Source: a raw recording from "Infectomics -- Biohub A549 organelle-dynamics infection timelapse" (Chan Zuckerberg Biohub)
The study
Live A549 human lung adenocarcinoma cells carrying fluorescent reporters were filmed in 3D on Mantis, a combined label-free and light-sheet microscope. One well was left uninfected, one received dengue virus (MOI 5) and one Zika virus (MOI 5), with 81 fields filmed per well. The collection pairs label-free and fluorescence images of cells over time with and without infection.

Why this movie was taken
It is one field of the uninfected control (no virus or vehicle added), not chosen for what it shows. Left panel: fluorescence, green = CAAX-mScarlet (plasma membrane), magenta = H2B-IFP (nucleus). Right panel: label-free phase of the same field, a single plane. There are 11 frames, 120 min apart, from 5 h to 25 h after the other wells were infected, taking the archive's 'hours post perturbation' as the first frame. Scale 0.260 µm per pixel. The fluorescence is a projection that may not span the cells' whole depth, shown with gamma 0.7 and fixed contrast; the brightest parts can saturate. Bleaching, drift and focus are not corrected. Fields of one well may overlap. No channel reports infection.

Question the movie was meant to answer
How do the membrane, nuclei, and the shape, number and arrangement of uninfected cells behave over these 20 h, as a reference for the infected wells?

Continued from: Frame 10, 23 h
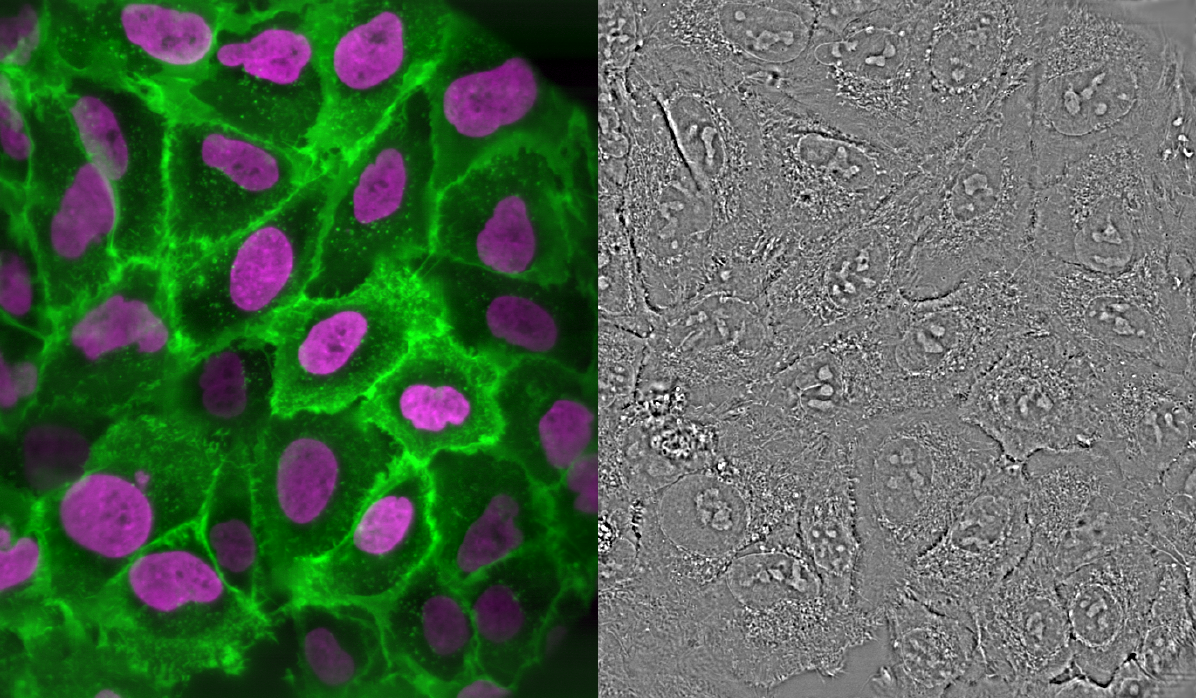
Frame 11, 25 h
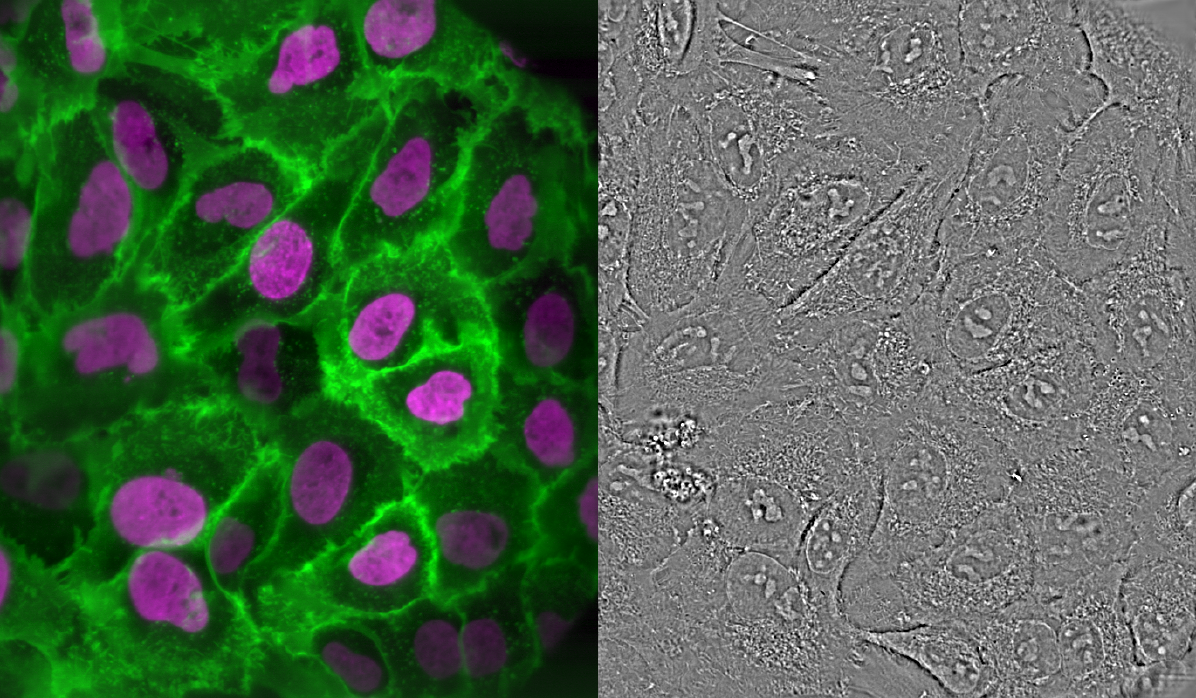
The sheet becomes nearly continuous, and its cells now mostly rearrange against neighbours. At the lower edge, one cell's thin lamella covers much of the last open substrate. The large front cell's daughters keep separating, their nuclei going from about 33 to 44 µm apart. The brightly labelled cell, once of the non-sister pair, moves its nucleus about 13 µm to sit beside the notched sister, and CAAX marks folded membrane at their new border.

Crowding probably also shapes nuclei. Beside the brightly labelled cell, a dim nucleus becomes waisted but keeps nucleoli, which argues against division. The nucleus with the possible micronucleus moves about 13 µm, nearly touching its neighbour's. The small body now abuts its own nucleus, and its H2B signal is about half the nuclear level, against slightly above it at 11 h; chromatin change or a move out of the projected depth could explain this.

At the upper left, straight strands span a new opening, so contacts still break locally. No definite mitosis is visible; one nucleus has the coarsest H2B texture in view, possibly early prophase. Two refractile clumps at the left lie on or in a cell with an intact dim nucleus, which favours debris. Over 20 h, this uninfected field combines migration, several divisions, irregular nuclei and transient tufts, without clear apoptosis.

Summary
Uninfected A549 cells form a motile sheet whose cells crawl, break and remake contacts, and divide. At 5 h about a dozen interphase nuclei border bare substrate. From 7 to 15 h the front cells push lamellae into the gap and their bodies follow, probably by actin-driven protrusion and adhesion, while cells behind them move partly independently. A spindle-shaped cell enters from the lower right and bridges the gap by 17 h; by 25 h the sheet is nearly continuous.

Division appears from 13 h, when a cell condenses its chromatin and begins rounding up; two interphase daughters lie there at 15 h. Probable divisions follow in the upper right (by 17 h) and upper left (19 h). The large front cell divides at 19–21 h, the spindle-shaped cell probably divides between 19 and 21 h, and a lower-right cell probably does so at 21–23 h. Retraction fibres mark the former footprint of several dividing cells, daughters respread within about two hours, and some sisters then crawl apart: the first pair reaches about 33 µm by 17 h and the front cell's pair about 44 µm by 25 h. Division and immigration together more than double the nuclei in view, from 13 to about 31.

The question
This movie answers the question partly. For this field, it clearly shows the uninfected sheet closing a gap (5, 11, 15 and 25 h), dynamic membrane ruffles and contacts, mostly intact interphase nuclei that are often notched, and mitosis followed by respreading (13–15 h and 19–23 h). No clear apoptosis occurs, although refractile material at the left may come from a cell that died earlier. It cannot give firm division or death rates: cells cross the borders, two-hour gaps hide events, and the projection misses some chromatin and thin cytoplasm. One field is also not a population reference, and infected wells must be compared at matched density, because crowding changes here too.

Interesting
1. Nuclear shape varies without virus. A recent upper-left daughter had a branched nucleus at 21 h that was more compact but still notched at 25 h, and the front cell's sisters differ in shape. Uneven reassembly or squeezing could explain this. I am confident of the shapes, less of the cause. Image every few minutes with labelled lamin, and inhibit myosin.

2. A possible micronucleus accompanies one spread cell from 9 to 25 h, its H2B signal falling from slightly above the nuclear level at 11 h to about half of it at 25 h. It could reflect an earlier segregation error. Rupture might expose DNA to cGAS and alter antiviral baselines, although a single-cell study found micronuclei poor activators of cGAS–STING [PMC10837050]. Its persistence is fairly clear; its identity is moderately likely, and the dimming could be a change of depth. Stain lamin B, centromeres and cGAS, and count micronuclei in every well.

3. Folded, CAAX-rich tufts come and go along margins (9–13 h, 19–21 h). They may be failed lamellipodia or macropinocytic ruffles, which could affect uptake; attached cell fragments remain possible for the most compact one. I am confident they are transient, unsure of their function. Image actin with fluorescent dextran and inhibit Arp2/3.

